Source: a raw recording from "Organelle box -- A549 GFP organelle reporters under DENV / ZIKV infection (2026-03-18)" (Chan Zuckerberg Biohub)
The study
Live human lung adenocarcinoma cells (A549), each well carrying one GFP-tagged organelle marker, were imaged in 3D every 6 h on a spinning-disk confocal, in two uninfected replicate wells, one Dengue-virus well and one Zika-virus well. The collection allows organelles and cell shape to be compared across these conditions.

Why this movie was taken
It is one field of uninfected control well A4, among 17 uninfected fields with this marker (wells A4 and B4); nobody chose it for what it shows. Left panel: GFP-tagged ATG101, a marker for autophagosome formation sites, as a maximum projection that may not span the cells' whole depth, reduced in size, shown with gamma 0.7 and fixed contrast; the brightest parts can saturate. Right panel: label-free phase of the same field, one plane, reconstructed from brightfield. No nuclear, membrane or infection channel is shown. Scale 0.353 µm per pixel. Only 4 frames, at 0, 6, 12 and 18 h after the first; cells can move, divide or detach unseen between them. Bleaching, drift and focus are uncorrected. Fields of one well may overlap and are not independent replicates.

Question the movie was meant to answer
How are the ATG101 signal and the cells' shape, number and arrangement in uninfected cells, and do they change over 18 h?

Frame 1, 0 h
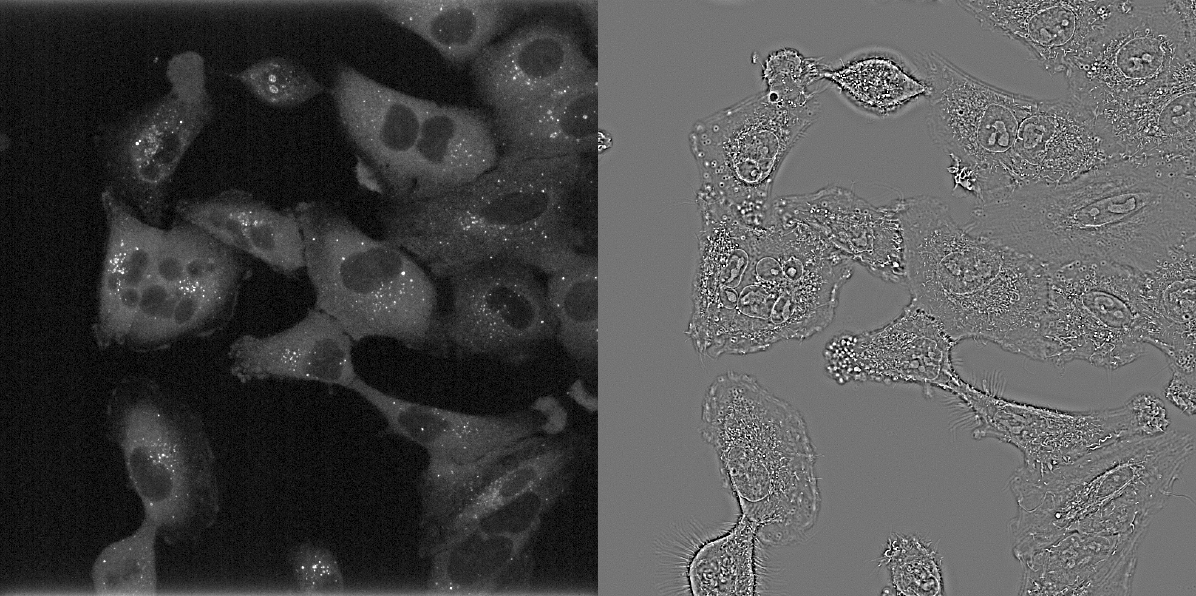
These A549 lung carcinoma cells carry GFP-tagged ATG101, a subunit of the ULK1 complex with ULK1, ATG13 and FIP200. In other work, ATG101 pairs with and stabilises ATG13 (PMC8430637). When nutrients or growth signals fall, the complex moves from the cytosol onto membranes near the ER, forming short-lived puncta where autophagosomes begin. Fed cells keep a low basal rate. This uninfected well tests how that baseline and the cells' arrangement drift over 18 h, the reference for Dengue and Zika.

At 0 h most ATG101 is a soluble cytosolic pool that leaves the nuclei dark, and many cells also hold bright puncta, often clustered beside the nucleus. This fits basal autophagy initiation, but one frame cannot give turnover, and some dots could be tag aggregates or autofluorescent lysosomes. A small spindle-shaped cell has ring-like signal around two bodies about 3 µm across, perhaps vesicles or inclusions.

The cells form a flat, largely contiguous sheet on one side and looser, polarised cells around open gaps on the other, together covering about 60% of the field. One cell has two nuclei. What looks like another single cell has several unequal nuclear profiles but two separate puncta clusters, so it may be two abutting cells, at least one multinucleate after past division errors. One cell blebs at its free end, while another bristles with probable retraction fibres, so adhesion and motility already differ without virus.

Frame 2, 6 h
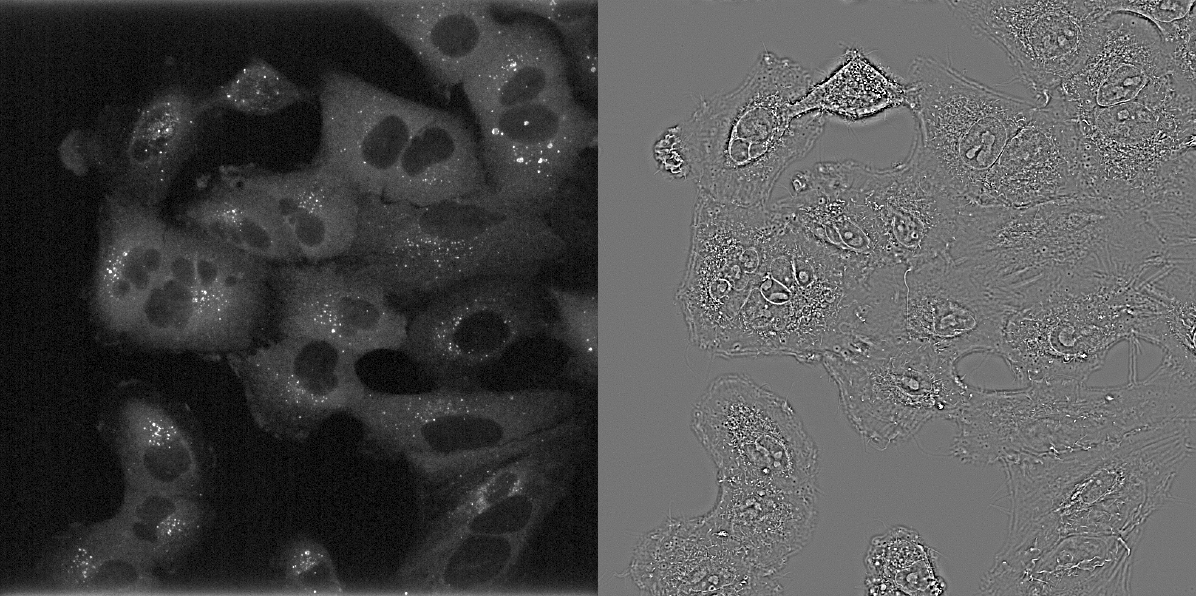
The uninfected cells have spread and closed ranks, raising their cover from about 60% to 70% of the field. The cell that was blebbing has flattened into a broad lamella, its tailed neighbour has widened, and the large gap beside them has been bridged, leaving two small holes within a more continuous sheet. This fits ordinary adhesion and migration, so that blebbing was not a terminal state.

Two cells with smaller nuclei now lie near where one large-nucleus cell sat, and the lower-left group has gained a nucleus. Unseen divisions are likely, though migration could explain both. The binucleate cell keeps both nuclei, and the left-hand group its several unequal ones, so these were not cells caught mid-division.

ATG101 remains mostly cytosolic with juxtanuclear puncta, and the field holds about as many puncta as at 0 h, consistent with steady basal initiation, although individual dots cannot be followed across 6 h. The spindle-shaped cell has lost its obvious rings and become angular. A cell at the upper right, which already held a few bright bodies, now has larger and brighter ones up to about 2.5 µm, some ring-like: perhaps autophagic or lysosomal vesicles, or tag aggregates. One bright spot again sits over the centre of its nucleus. Even without virus, then, ATG101 patterns vary between cells.

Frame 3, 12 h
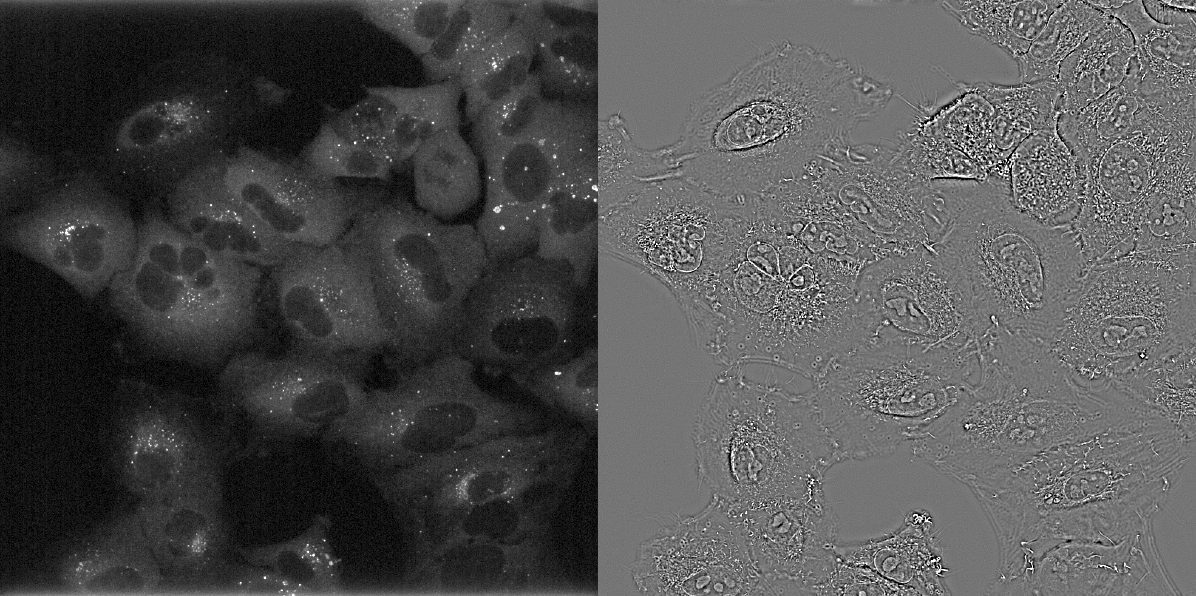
The uninfected cells keep migrating and spreading, turning scattered groups into a more connected sheet that covers about 80% of the field. The two holes on the right have closed and the lower-left group has reached the cells above it, leaving only a slit between them. A wide gap remains open below, beside which the formerly isolated bottom cell now touches that group. The weakly ATG101-positive cell at the upper left has flattened into a very broad lamella.

The left-hand "multinucleate cell" was probably two close neighbours: two cells, each with its own puncta cluster, have now drawn apart, and one keeps several unequal nuclei. The spindle-shaped cell has left its place; a similarly granular cell wedged into the upper-right group may be the same one.

The binucleate cell is gone, and a compact, rounded cell lies where it was. ATG101 now fills the middle of this cell around two faint, irregular shadows, and no nuclear outline is visible. This cell has probably lost its nuclear envelope and entered mitosis, perhaps as the binucleate cell itself with two chromosome masses, though thickness could also blur a nucleus. It holds very few puncta.

Elsewhere ATG101 stays cytosolic with juxtanuclear puncta, with no field-wide sign of autophagy induction. Large bright bodies remain in the upper-right group. In other work, ATG13, which works with ATG101, stays at an initiation site for only about 3 min (PMC7138195), so if these are the same bodies, aggregates or lysosomes are likelier.

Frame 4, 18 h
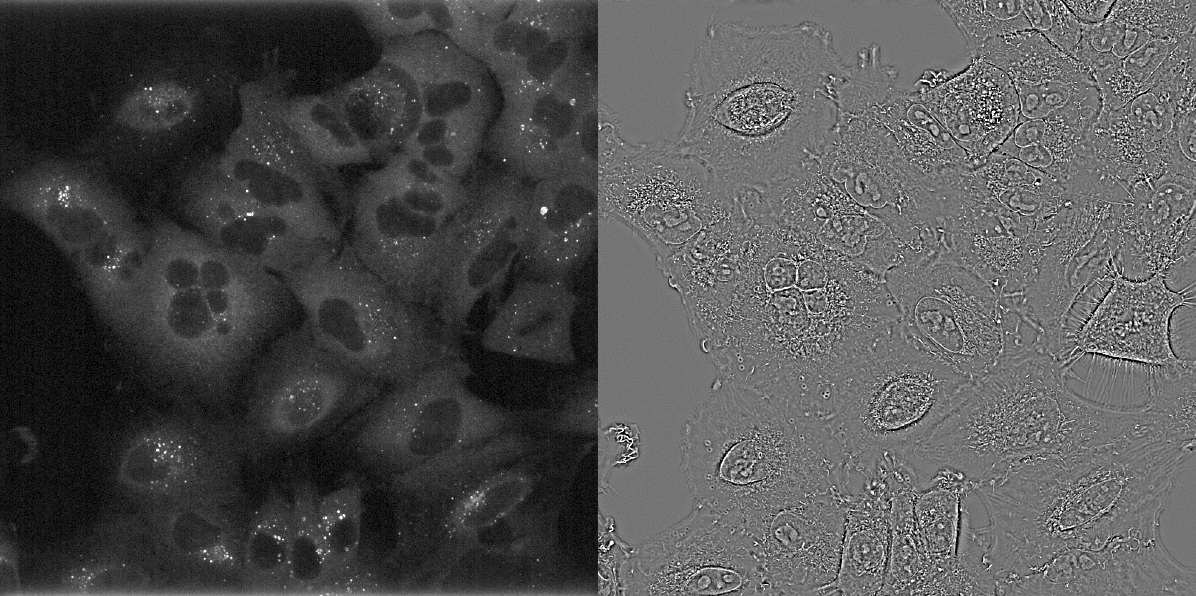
The uninfected sheet keeps closing, to nearly 90% of the field: spreading cells have filled most of the lower gap and the slit beside the lower-left group. Three compact, puncta-rich cells now stand side by side at the bottom edge, through division or migration.

On the right, a broad cell has contracted into an angular body, opening a gap crossed by retraction fibres. Its large oval nuclear shadow has become a dark bar about 14 µm long and 3 µm wide, with cytosolic ATG101 on both sides. This is most likely a metaphase plate seen edge-on, excluding soluble ATG101, in a cell still held at its corners while rounding for division. In other work, CDK1 dismantles focal adhesions at mitotic entry, allowing rounding and leaving retraction fibres (PMC9106588). The cell's puncta are fewer and no longer clustered beside a nucleus.

The compact cell with no nuclear outline at 12 h is gone. Two flattened neighbouring cells, each with several unequal nuclei, lie there, which fits a faulty mitosis that was completed unseen. Small nuclei with their own puncta cluster have also appeared between the left-hand neighbour and the multinucleate cell, by division or arrival.

The multinucleate cell persists, its puncta cluster faded. ATG101 elsewhere remains mainly cytosolic with juxtanuclear puncta, and a large bright body remains among the right-hand cells. Over these four snapshots, arrangement changes more than ATG101 distribution, with no field-wide autophagy induction evident.

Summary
ATG101 belongs to the ULK1 complex, which in other work moves from the cytosol to ER-associated membranes to start autophagosomes. In these uninfected A549 cells it stayed mostly cytosolic and excluded from interphase nuclei, with variable puncta often clustered beside the nucleus. This fits a low basal initiation rate, although puncta alone cannot show turnover or flux.

At 0 h, a sheet bordered looser, tailed cells, one of them blebbing. By 6 h the blebbing cell had spread and a large gap had been split into two small holes. By 12 h those holes had closed and the lower-left cells had joined those above; by 18 h a wide lower gap had mostly filled. Migration and spreading explain much of this, with cell divisions probably adding cells: one compact cell at 12 h was probably mitotic, and a right-hand cell at 18 h most likely shows a metaphase plate, having contracted on retraction fibres and opened a new gap. A cell with several unequal nuclei survived throughout, showing that this state lasts at least 18 h.

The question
Largely, for this one field. Cells covered roughly 62, 72, 80 and 88% of it at 0, 6, 12 and 18 h. The number of detectable ATG101 puncta stayed near 360 to 390, so they thinned from about 14 to 9 per 1000 µm² of cell as the cells spread, and the median signal over cells changed by less than a tenth. There was no field-wide redistribution. Three other uninfected fields, two from the second well, also filled in (to 74 to 94% cover) and kept or gained puncta, without a rise per cell area, so the trend is not peculiar to this field. Small changes in initiation cannot be excluded, because dim puncta are missed and bleaching or focus could alter counts. Nuclear profiles appear to increase, but this field cannot fully separate division from migration, and multinucleate cells make nuclei a poor proxy for cell number.

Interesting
1. Multinucleate cells: the left-hand cell keeps several unequal nuclei from 0 to 18 h, once its close neighbour is told apart. At the upper right, a binucleate cell (0 and 6 h), a probable mitotic cell (12 h) and two neighbours with several unequal nuclei each (18 h) occupy the same place in turn. Persistence of the first is fairly certain; that the second is one lineage, a binucleate cell dividing abnormally, is a guess. In other work tetraploid cells can divide multipolarly (PMC11287020). DNA and membrane labels, imaged every 5 to 10 minutes, would test it.

2. Few puncta in mitotic cells: the compact cell at 12 h has almost none, and the metaphase-like cell at 18 h has 8 where it earlier had about 20. Rounded, probably mitotic cells in other uninfected fields also hold few puncta, one with the same dark bar. Other work reports that autophagosome initiation is repressed in mitosis (PMC7138195), while another group finds ULK1 and ATG13 diffuse yet mitotic autophagy active (PMC7282624). Confidence in mitosis is fairly high at 18 h and moderate at 12 h; thickness may hide some puncta. A histone marker and puncta counts by cell-cycle stage would help.

3. Large bright bodies: right-hand cells contain them in every frame, smaller at 0 h and up to nearly 3 µm at 12 and 18 h. A bright spot over the centre of one nucleus recurs at 0, 6 and 12 h, suggesting a long-lived structure rather than an initiation site, although identity across 6 h is not proven. Aggregates, lysosomes or stalled autophagic structures are possible. Untagged controls, FIP200, p62 and LAMP1 staining, and FRAP could distinguish them.

